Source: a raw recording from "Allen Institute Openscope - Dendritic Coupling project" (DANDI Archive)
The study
The authors image apical dendrites and cell bodies of pyramidal neurons in visual cortex of awake mice, and test whether dendrite-soma coupling depends on how well visual input matches predictions. Mice are habituated to Gabor-patch sequences and natural movies whose patterns are violated in later sessions.

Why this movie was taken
It is one of many recordings, not chosen for what it shows. Head-fixed male mouse 644972 (Rbp4-Cre;Camk2a-tTA;Ai93, 156 days old), free to run on a wheel; anteromedial visual area. Layer 5 pyramidal neurons express GCaMP6f (brighter when calcium rises with activity). Two planes are filmed simultaneously by two-photon: left, nominal depth 14 µm, aimed at apical dendrites; right, 298 µm, aimed at cell bodies. Contrast is fixed but separate for each panel; a bright cell can ghost at the same spot in the other panel. Blank screen 0 to 9.9 s; then regular Gabor sequences to 50.1 s (four 0.3 s images, then 0.3 s blank, every 1.5 s), no violations. Recorded running speed is about 0 throughout. Motion-corrected and denoised by the authors; raw rate 9.5 Hz, 3 raw frames averaged per frame (about 0.32 s), so faster changes are blurred. Scale not recorded; view may be rotated or mirrored.

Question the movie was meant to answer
Does activity in each plane change over time or with the visual stimulus, where, and do the two planes vary together?

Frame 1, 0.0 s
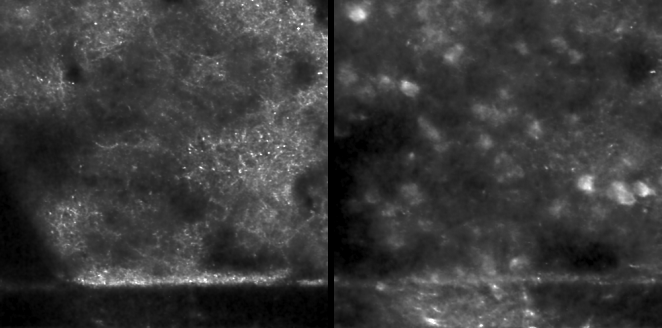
These are layer 5 pyramidal neurons, the main output cells of cortex, sampled near both ends of their long apical dendrites. Just below the pia, their tufts collect mostly long-range and feedback input, while the cell bodies far below integrate basal and apical drive and fire. In other work, back-propagating spikes carry calcium up into the tuft, and dendritic calcium spikes can promote bursts at the soma, so the two compartments may act together or separately. GCaMP6f reports calcium in each, and the Gabor sequence will test whether predictable images engage them, alone or together.

For now the mouse is still, facing a blank screen, so any activity would be spontaneous. The superficial plane holds a patchy mesh of thin processes and bright puncta, as expected of tuft branches and spines cut across by the focal plane; the dark gaps are probably vessels or their shadows. In the deep plane most somata are dim and blurred into neuropil, and only a few, including a small cluster, are bright. Those cells may be active or may simply express more indicator; one frame cannot tell. Nor can it assign a tuft branch to a soma. The band shared by both planes along one edge is probably a registration or scan artefact, so I would not read activity there.

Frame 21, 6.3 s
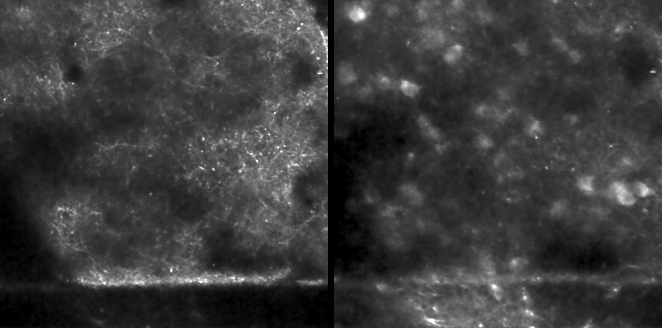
With nothing on the screen, individual layer 5 neurons are firing spontaneously in brief, sparse bouts. At about 2.2 s, a patch in the soma plane that had been near background lights up, then is nearly dark again by 3.2 s. By then a different soma has flared together with one member of the bright cluster, and an elongated cell nearby follows, peaking at 3.5 s; all have mostly fallen back by 4.1 s. Such short transients fit GCaMP6f reporting small groups of spikes. That cluster cell had also dimmed after 0.0 s, so it was probably active then, whereas its steady neighbours more likely have high baseline calcium or expression.

At 2.2 s, several short tuft segments also brighten and fade within a second, suggesting local dendritic calcium entry or back-propagated spikes. They do not lie over the active soma patch, so ghosting is unlikely, but one near-coincidence cannot establish coupling. At 6.0 s, a branch along the tissue edge and part of one tuft patch jump up within a single sample while one soma rises modestly. So abrupt a rise in selected branches points to calcium entry rather than a focal shift, though nothing ties them to that soma.

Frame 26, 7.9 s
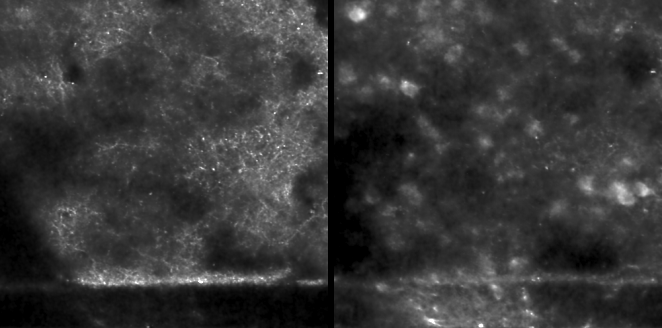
Spontaneous activity is subsiding into a quiet stretch, with the screen still blank. The soma that had risen modestly at about 6.0 s is back near its resting level by 6.9 s and stays there, as expected when spiking stops and calcium is cleared from the cell and GCaMP6f. The elongated cell fades modestly over the same period. The bright cluster barely changes, which supports high baseline calcium or expression there.

In the superficial plane, the branch along the tissue edge is already fading at 6.3 s and is nearly gone by 6.9 s, and the small tuft patch dims with it. A rise within one sample followed by a fall over about a second is the shape of a GCaMP6f transient, so dendritic calcium explains it better than tissue drifting through focus. The overlap with the soma could reflect shared activity, but nothing shows that these branches belong to that cell. With no images shown, none of this is stimulus-driven.

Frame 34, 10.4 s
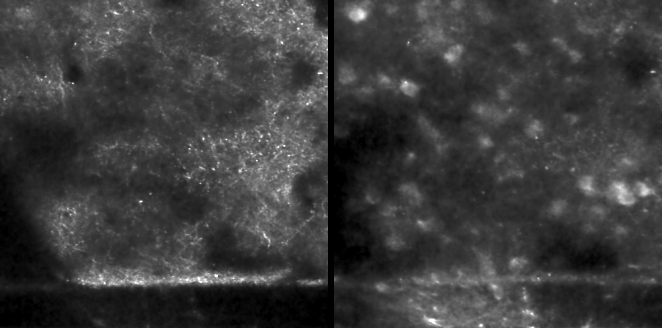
A few layer 5 neurons and isolated tuft segments become active around the first Gabor images, ending a quiet stretch that lasts through 9.5 s. By 10.1 s, two neighbouring deep-plane structures have brightened, a rounded soma and a smaller, compact profile that could be a soma or proximal dendrite. Both are slightly dimmer at 10.4 s, when a separate soma has risen. The timing suits a brief onset response, but the screen changed at 9.9 s and earlier bouts looked similar, so one onset cannot exclude spontaneous firing. Most somata, including the bright cluster, barely respond.

In the tuft plane, one short dendritic segment rises faintly at 10.1 s and strongly by 10.4 s, and a separate punctum also lights up. Calcium entry confined to that branch is plausible, though only its in-focus stretch may be visible. No matching bright soma lies at its position in the deep plane, which argues against ghosting. The shared timing hints at common drive, but cannot show these compartments belong to the same neuron.

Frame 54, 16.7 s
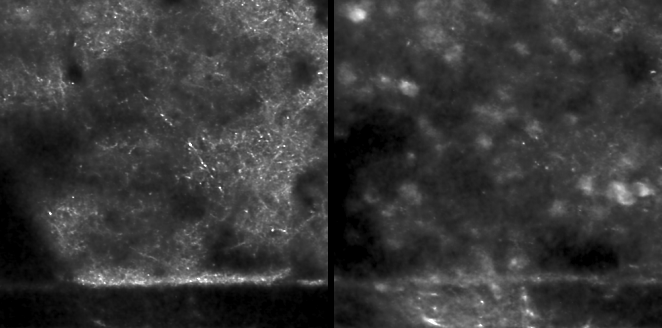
The first Gabor cycles bring a series of brief single-cell events, and then a longer spell of tuft activity, rather than a raised level across the layer 5 population. The branch and punctum seen at 10.4 s have faded by 11.3 s. The soma just rising then peaks strongly at 10.7 s, and another flares by 11.3 s and is back down by 12.0 s, each fitting a short spike burst. At 12.9 to 13.2 s the middle member of the bright cluster, the rounded soma active at onset and a cell at the tissue edge rise together, then fall by 13.9 s.

The tuft plane changes later. By 14.2 s a diagonal chain of beaded segments stands out with a short segment roughly in line with it, and both persist at 16.7 s. The alignment suggests one process, probably a dendrite, though a beaded axon is possible. GCaMP6f usually decays within about a second after spiking, so a signal lasting over 2 s needs repeated calcium entry. Around 15.1 to 15.8 s many other tuft segments, including the edge branch, also flash and fade, while no large soma response appears outside the strip beyond the edge band. No soma follows the chain's time course, so there is no evidence of coupling here, though the parent may lie out of view.

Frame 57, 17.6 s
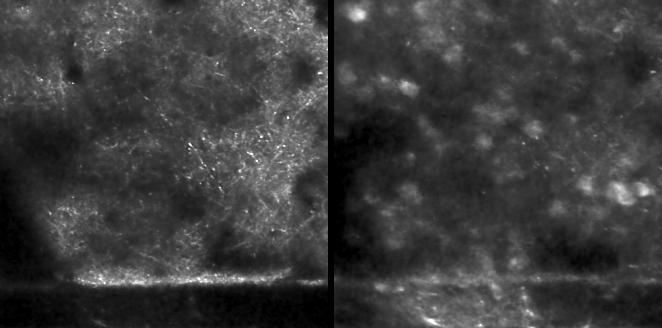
Calcium in the active tuft branches is being cleared. The diagonal beaded chain and the short segment in line with it both dim stepwise over about 0.9 s, a rate compatible with GCaMP6f decay once calcium entry stops. Nearby puncta and a thin process keep their brightness, which favours a change in calcium over an axial shift, though a local shift is not excluded. Their shared decline could mean one neuron's branches or common input.

As they fade, another short tuft segment, dim at 17.3 s, brightens by 17.6 s, so activity is passing between branches rather than engaging the whole tuft. In the deep plane, one soma rises modestly by 17.3 s and stays up, while the bright cluster is steady. The soma and new segment lie at different positions, arguing against ghosting. Their closeness in time does not establish coupling, and one Gabor cycle cannot show stimulus locking.

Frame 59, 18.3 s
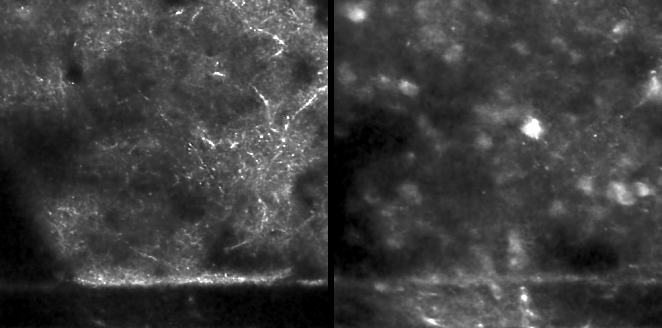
Several layer 5 neurons and a broad set of tuft branches fire nearly together, the clearest joint activity of both planes so far. At 18.0 s one soma and a few tuft segments are only slightly up. By 18.3 s that soma is intensely bright, another at the tissue edge and an elongated profile have risen, and long dendritic stretches light up across one side of the tuft plane. So fast a rise suggests spike bursts at the soma and, in the tufts, back-propagated or dendritic calcium spikes. The cluster and background mesh are steady, arguing against an axial shift.

This spread corrects my impression that activity only passes between isolated branches. The edge soma overlaps a bright tuft branch, so ghosting may contribute there, but the elongated profile has no tuft counterpart. Shared drive is plausible; parentage and which compartment led are unresolved. Earlier cycles sampled showed nothing this widespread, so it is not a fixed response to each sequence.

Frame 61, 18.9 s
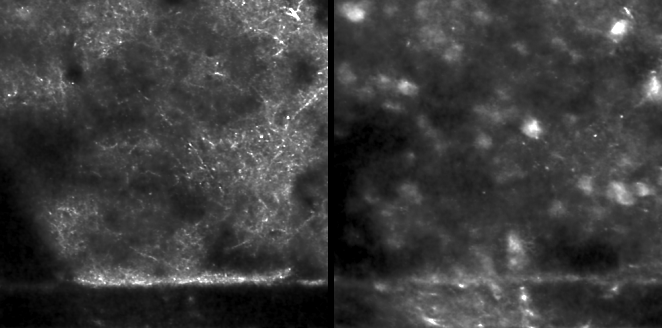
The joint burst is ending in most tuft branches while activity passes to another neuron. The long dendritic stretches stay bright to 18.6 s, then largely fade by 18.9 s. The central soma also holds, then dims, but remains well above its resting level. Thin dendrites have more membrane per volume and probably clear calcium faster, although the soma may also have kept firing. The edge soma peaks at 18.6 s before declining, later than the central soma, so these cells were not fully synchronous.

A further soma, dim at 18.3 s, rises at 18.6 s and is intensely bright by 18.9 s. A forked tuft segment near its lateral position brightens in step, against the general fading. This is a good candidate for shared activity, but not proof that they belong to one neuron. The thin process beside this soma coincides with that fork and is probably its ghost; the rounded soma has no such tuft match. Staggered responses within one Gabor cycle do not establish stimulus locking.

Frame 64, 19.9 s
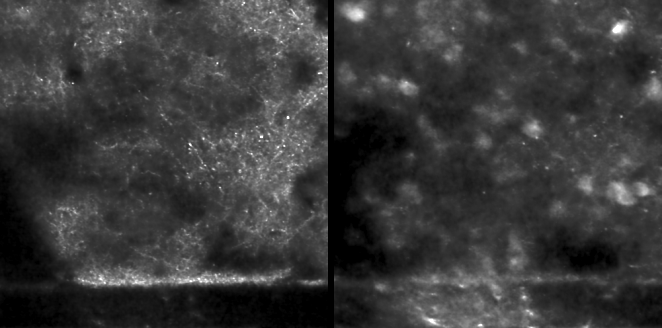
The joint burst has ended, and its cells are relaxing toward baseline while one more neuron and a profile beyond the edge band fire briefly. The central soma, edge soma and elongated profile dim over successive samples, to between a quarter and a half of their peak rise by 19.9 s, as expected when spiking stops and calcium is cleared. The bright far soma, already up at 18.9 s, peaks at 19.2 s and is down by more than half at 19.9 s; the profile beyond the band is bright to 19.5 s. So activity trails off cell by cell. The middle of the cluster stays level, so this is not a general loss of focus.

The candidate soma-tuft pair separates on decay. The forked branch is still bright at 19.2 s, fades by 19.5 s and is nearly gone by 19.9 s, while the late-firing soma dims only modestly. Faster clearance in thin dendrites, or continued somatic spiking, could explain this, as could their belonging to different neurons. The thin process beside that soma disappears with the fork, which strengthens the ghost reading.

If cycles run on from 9.9 s, a new Gabor sequence began near 18.9 s, yet it did not re-evoke the widespread burst, which further weakens the case for a fixed response to each sequence.

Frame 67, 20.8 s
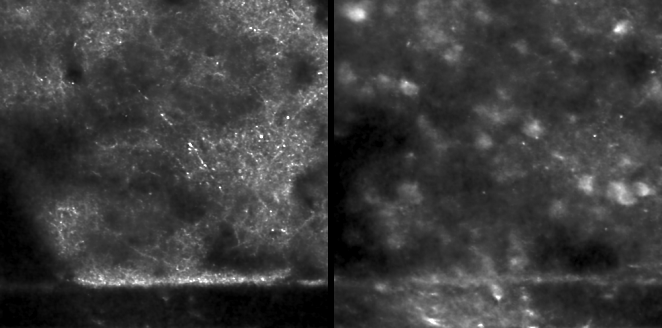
The same tuft branches that were active earlier are taking in calcium again, with no clear somatic partner. The diagonal beaded chain begins to rise by 20.2 s and is brighter still at 20.8 s. The short segment in line with it, its earlier companion, rises in the same samples. Nearby puncta and the mesh hold steady, which again favours calcium entry over a focal shift. This repeated pairing strengthens the idea that they share a neuron or an input.

In the deep plane, calcium is still clearing from the burst: the late-firing soma and the edge soma both dim. New rises are small or separate. The cluster member nearest the field centre brightens modestly by 20.8 s, a short, thin process, probably a dendrite, appears at a position away from the chain, and a cell beyond the shared edge band starts to rise. None has shown the chain's earlier long time course, so the tuft event could be local, or its soma could lie out of view. If cycles run on from 9.9 s, a sequence began near 20.4 s, after the chain had started to rise, so this onset is not a response to it.

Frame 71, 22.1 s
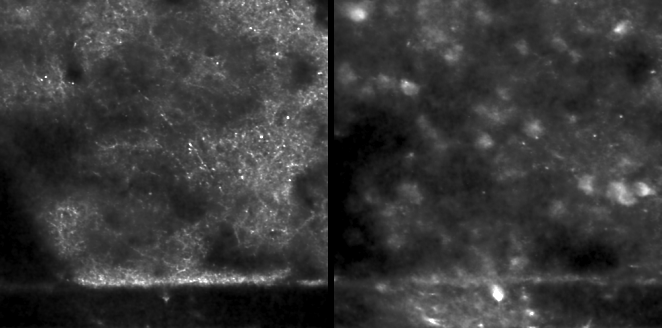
The tuft event is ending, while a deep-plane neuron beyond the edge band fires strongly and an earlier one fires again. The diagonal beaded chain and its companion segment are still fairly bright at 21.1 s, then both dim clearly by 21.4 s, again falling together as a shared neuron or input would predict. The short deep process peaks at 21.1 s and fades with them, so it could be part of the same event, though its parentage is unknown.

The cell just beyond the shared edge band, partly risen at 20.8 s, lights up fully by 21.4 s and stays intense to 22.1 s. The band is steady, so this is probably a spike burst with continued firing, although its mapped position there is uncertain. A small spot at the matching tuft-plane position brightens too and is probably its ghost, not coupling. The late-firing soma of the 18.9 s burst had been dimming, but it rises again at 21.4 to 21.7 s before falling at 22.1 s, so it spiked anew without its forked tuft branch lighting up. The edge soma only dims. If cycles run on from 9.9 s, both somatic rises came late in a sequence, unlike the tuft event near the start.

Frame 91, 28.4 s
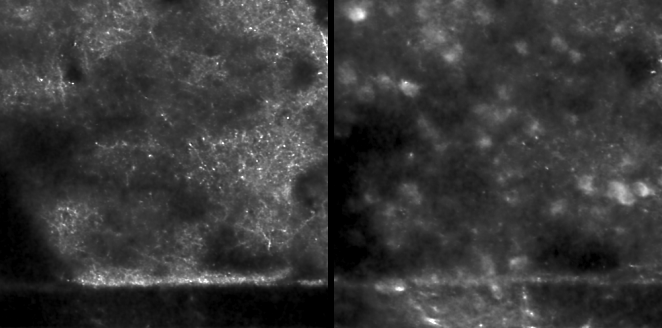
Activity stays sparse and moves between individual cells and tuft branches for most of about four Gabor cycles, ending with a small tuft episode at 28.1 s. The neuron just beyond the shared edge band is still intense at 23.6 s, shrinks to a bright tip by 24.3 s and is a dim profile by 25.2 s. Its firing probably stopped around 24 s, letting calcium clear. A compact structure near that cell flares at 25.8 to 26.2 s, with a tuft-plane spot at its position, probably a ghost. At 25.5 s two neighbouring somata flare in the same sample, one of them the cell that fired at 3.2 and 10.7 s, and both fade by 26.5 s.

In the tufts, the diagonal chain brightens at about 24 s and again around 26.8 s, without those somata. A thin dendrite in a dark gap is bright at 23.6 s. At 28.1 s the edge branch seen at 6.0 s, a dendrite by the dark gap and several other segments rise together, along with one deep profile near the band. That profile does not lie under them, so ghosting is unlikely, but shared input and chance remain open. The cluster changes little.

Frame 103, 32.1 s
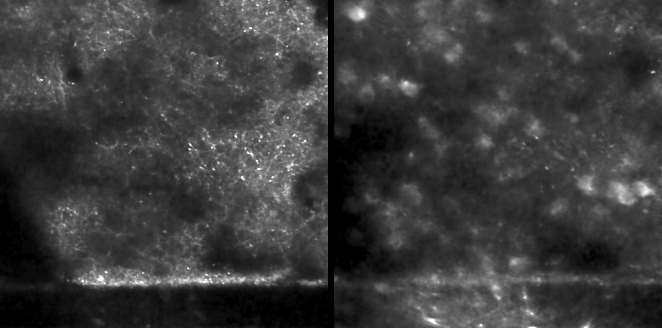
Layer 5 activity stays sparse, passing between single cells and short tuft segments, over about two and a half Gabor cycles. The profile near the shared edge band, bright at 28.4 s, has largely faded by 29.0 s and is gone by 29.6 s, fitting one brief spike burst followed by calcium clearance. The diagonal tuft chain then takes in calcium once more, peaking at 29.6 s with no soma following it.

A soma near the bright cells at the far side of the deep plane flares strongly at 30.6 s, with a dim centre as expected of GCaMP6f excluded from the nucleus, and is down to half by 30.9 s. Two tuft segments rise and fall in the same samples, at positions away from that ring-like soma, so ghosting is unlikely; the timing is suggestive but does not show that they belong to it. What appears to be the same neuron that fired from 21.4 s brightens at its tip to 31.2 s and is fading by 32.1 s, a weaker response than before.

The short branch and the margin bright at 28.4 s fade by 29.0 s. The cluster stays level until its member nearest the tissue edge rises modestly at 31.8 to 32.1 s.

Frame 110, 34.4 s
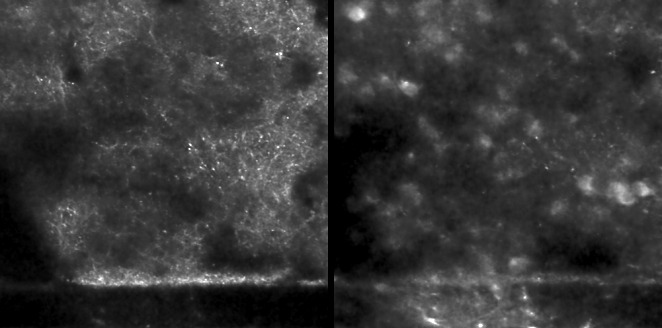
Two layer 5 neurons fire together, then activity passes to a third. A soma some distance from the bright cluster is rising at 32.8 s, peaks at 33.1 s, and is mostly down by 33.4 s, consistent with a few spikes. The cluster member nearest the field centre peaks in the same sample, at 33.1 s, and settles more slowly, by 33.7 to 34.0 s; the middle member stays level, so this is not a focal change. Beyond the shared edge band, a compact profile, possibly a soma or a dendrite in cross-section, lights up at 33.7 to 34.0 s and is fading by 34.4 s.

In the tufts, two small segments flash at 32.5 s, and many puncta in the dense patch dim by 32.8 s. Waning activity could explain this, but the edge band dims too, so a slight focal shift is possible. Two small groups of puncta then brighten by 34.0 s, more plausibly local calcium entry. They overlie no active soma, so ghosting is unlikely. The paired somatic peak has no clear tuft counterpart, so these events show neither clear coupling nor a shared stimulus response.

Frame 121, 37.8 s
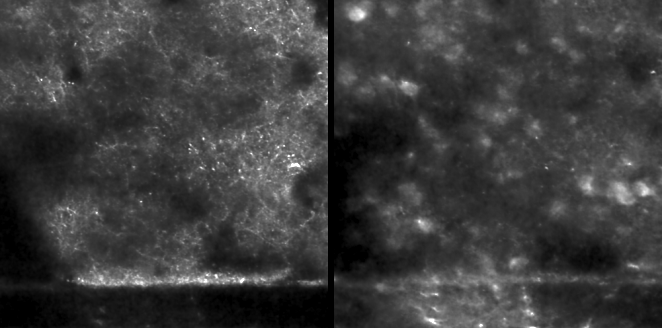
Layer 5 activity continues as short, separate episodes, with somata and tufts active close in time but not in step. The two groups of tuft puncta seen at 34.0 s are fading by 35.0 s, when the familiar diagonal chain flares along with its companion segment; both are fading by 35.6 s. A deep-plane punctum that brightens with the chain matches its position, so it is probably a ghost.

At 36.2 s one soma flares clearly, and at 36.6 s, as it is already falling, several tuft segments light up together; both are mostly back down by 37.2 s. That soma lies away from the segments, so ghosting cannot explain it, though a thin deep process at one segment's position probably is a ghost. Back-propagating spikes reach the tuft within milliseconds, so a lag of about one sample, 0.3 s, fits a loose association or different cells better than one shared spike burst. A neuron beside the bright far soma then fires briefly at 37.2 s. By 37.8 s another soma and a short tuft stretch are bright at separate positions.

Such coincidences fit shared input, but chance overlap is possible and parentage unknown. Different cells take part in successive cycles, with no consistent stimulus response.

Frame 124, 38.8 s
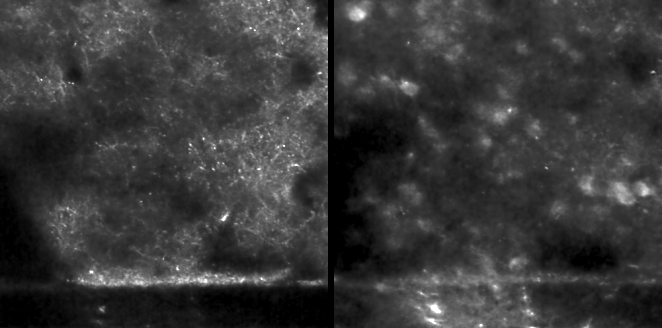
Activity is handed from one layer 5 neuron to the next, and the tufts change over at about the same time. The soma and short tuft stretch that were bright at 37.8 s hold to 38.1 s, then fall together: by 38.4 s the soma keeps about a third of its rise and the tuft stretch about half, and the soma nears baseline at 38.8 s. Parallel onset and decline make this a coupling hint, not proof of parentage, and the tuft is not the faster to clear here.

Meanwhile a second soma rises at 38.1 s, peaks at 38.4 s and is falling by 38.8 s, as a brief spike burst would produce. The bright point on its edge outlasts the fall and may be a proximal dendrite. A new tuft segment appears at 38.4 s but stays bright as that soma fades, so the pairing is loose; no active soma lies at its position, making ghosting unlikely.

Beyond the shared edge band, a compact profile flares by 38.8 s, and the matching tuft-plane spot is probably its ghost.

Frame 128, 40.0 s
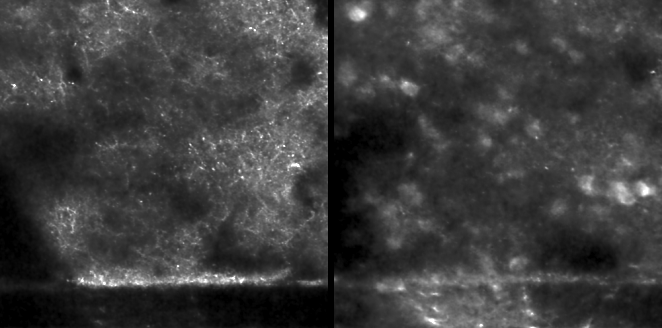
After a short lull, several layer 5 neurons and tuft branches become active within a single sample. The tuft segment and compact profile bright at 38.8 s are much dimmer by 39.1 s, as is the bright point on the soma's edge, and little new appears until small rises at 39.7 s. Calcium entry has apparently stopped in these structures, leaving clearance to dominate.

By 40.0 s a short tuft segment beside a dark, probably vascular, gap is intense, a distant punctum lights up and another tuft patch strengthens. The segment is the same stretch that was active at 37.8 s, but the soma bright with it then now rises only slightly, which weakens that pairing. In the deep plane, a blurred, probably out-of-focus soma, a profile near the edge band and the cluster cell nearest the tissue edge rise, while its cluster neighbours barely change, arguing against a focal shift. The intense segment matches no active soma, but ghosting could contribute where the tuft patch lies close to the blurred soma.

Shared drive is plausible. If cycles run on, a sequence began near 39.9 s; this is almost too soon for a visual response, and one coincidence cannot show locking.

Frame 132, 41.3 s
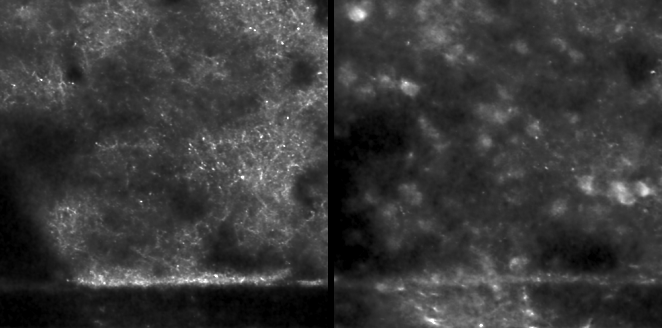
The multi-cell episode ends within about a second, after one more layer 5 neuron joins and the others clear their calcium. A soma only slightly up at 40.0 s flares by 40.3 s, along with a weaker rise in the patch touching it. It is already dimmer at 40.7 s and almost gone by 41.3 s, as a short spike burst without continued firing would produce.

The intense tuft segment beside the dark gap and the distant punctum hold to 40.3 s, then fall together to less than half by 41.0 s. The blurred soma and the cluster cell nearest the tissue edge also relax, while the profile near the edge band stays high to about 40.7 s before falling, so it probably kept firing longer. Neighbouring somata stay level, which argues against a focal shift. The new soma has no clear tuft counterpart, so any dendritic partner is out of view or too weak to detect.

If cycles run on, its rise followed a sequence onset by a plausible visual delay, but one response cannot separate stimulus drive from spontaneous firing.

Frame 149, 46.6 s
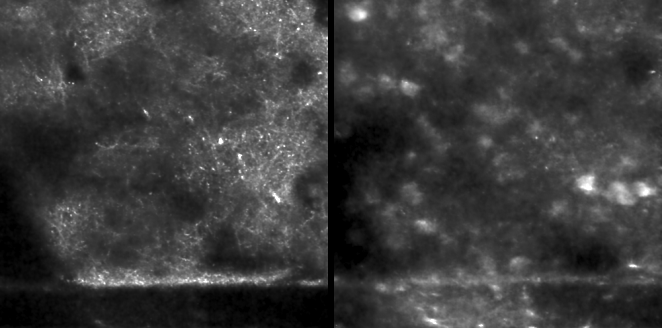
Layer 5 activity comes in three separate episodes, each involving both planes but different cells and branches. The familiar diagonal tuft chain rises from 41.6 s and is bright at 41.9 to 42.2 s, when a soma flares intensely; both fall over the next second, the soma staying slightly raised to 44.1 s. That soma was silent during the chain's earlier episodes, so the overlap is more likely chance or shared drive than one neuron. At 43.8 s another set of tuft segments lights up with one soma, and by 44.1 s others join, including a thin process by a dark gap, with two compact deep profiles; all have faded by 44.8 s. After a lull, the cluster member nearest the field centre is strongly active at 46.6 s, with its opposite neighbour, two other deep profiles and several tuft segments.

The main tuft segments at 46.6 s overlie no active soma, so ghosting cannot explain that pairing. The middle cluster cell stays level, so a focal shift would not account for it. Repeated co-activity favours shared drive or back-propagation, though parentage is unknown. If cycles run on, the episodes fall at differing phases and skip a cycle, so stimulus locking remains unsupported.

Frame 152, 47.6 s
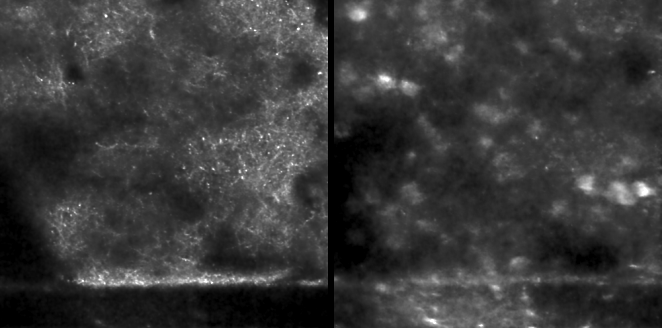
The episode that began by 46.6 s is ending while a different layer 5 neuron begins to fire. The main tuft segments and the strongly active cluster cell hold to 47.0 s. By 47.3 s most segments are at a quarter to a half of their peak rise and the soma at about half, so the dendrites fall only slightly ahead; by 47.6 s most segments are near baseline and the soma is still visible. Quicker clearance in thin processes would explain the small difference, as would different neurons or residual somatic firing. The middle cluster cell is steady, so a focal shift is unlikely; the cell on the cluster's other side peaks at 47.0 s and also declines, so two cluster members were active together.

A soma beside the bright far soma starts to rise at 47.3 s and is intense by 47.6 s, probably a spike burst. A short tuft segment brightens over the same samples at a different position, so ghosting is unlikely. It is a candidate for coupling, but its parentage is unknown. If cycles run on, this rise begins around the 47.4 s onset, too early to credit to that sequence.

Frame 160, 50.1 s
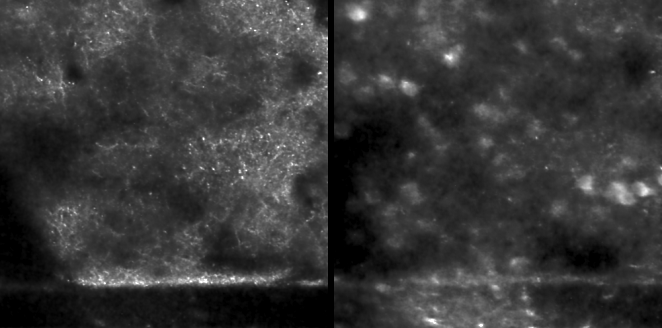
Layer 5 activity peaks in one more joint episode, then gives way to a lull and two late-firing cells. By 47.9 s the soma intense at 47.6 s is still bright, and two others have flared: one at the tissue edge, with the dark centre expected of indicator excluded from the nucleus, and one in the middle of the field. Tuft segments around the dark gap light up in the same sample. Some lie close to the first soma, so ghosting could contribute, but they peak after it does, and the segment farther along the gap matches no active soma.

The tuft segments and middle soma are largely down by 48.5 to 48.8 s. The edge soma peaks one sample later, at 48.2 s, then loses about half its signal per sample and nears baseline at 49.2 s; its later peak suggests slightly later firing, and its decline is ordinary calcium clearance.

The cycle expected at 48.9 s brings no similar episode. Only a profile at the far margin rises, peaking at 49.8 s, and a soma that had fired several times before flares by 50.1 s, without a clear tuft partner. The recording thus shows intermittent co-activity of the two planes, but neither proven dendrite-soma coupling nor consistent stimulus locking.

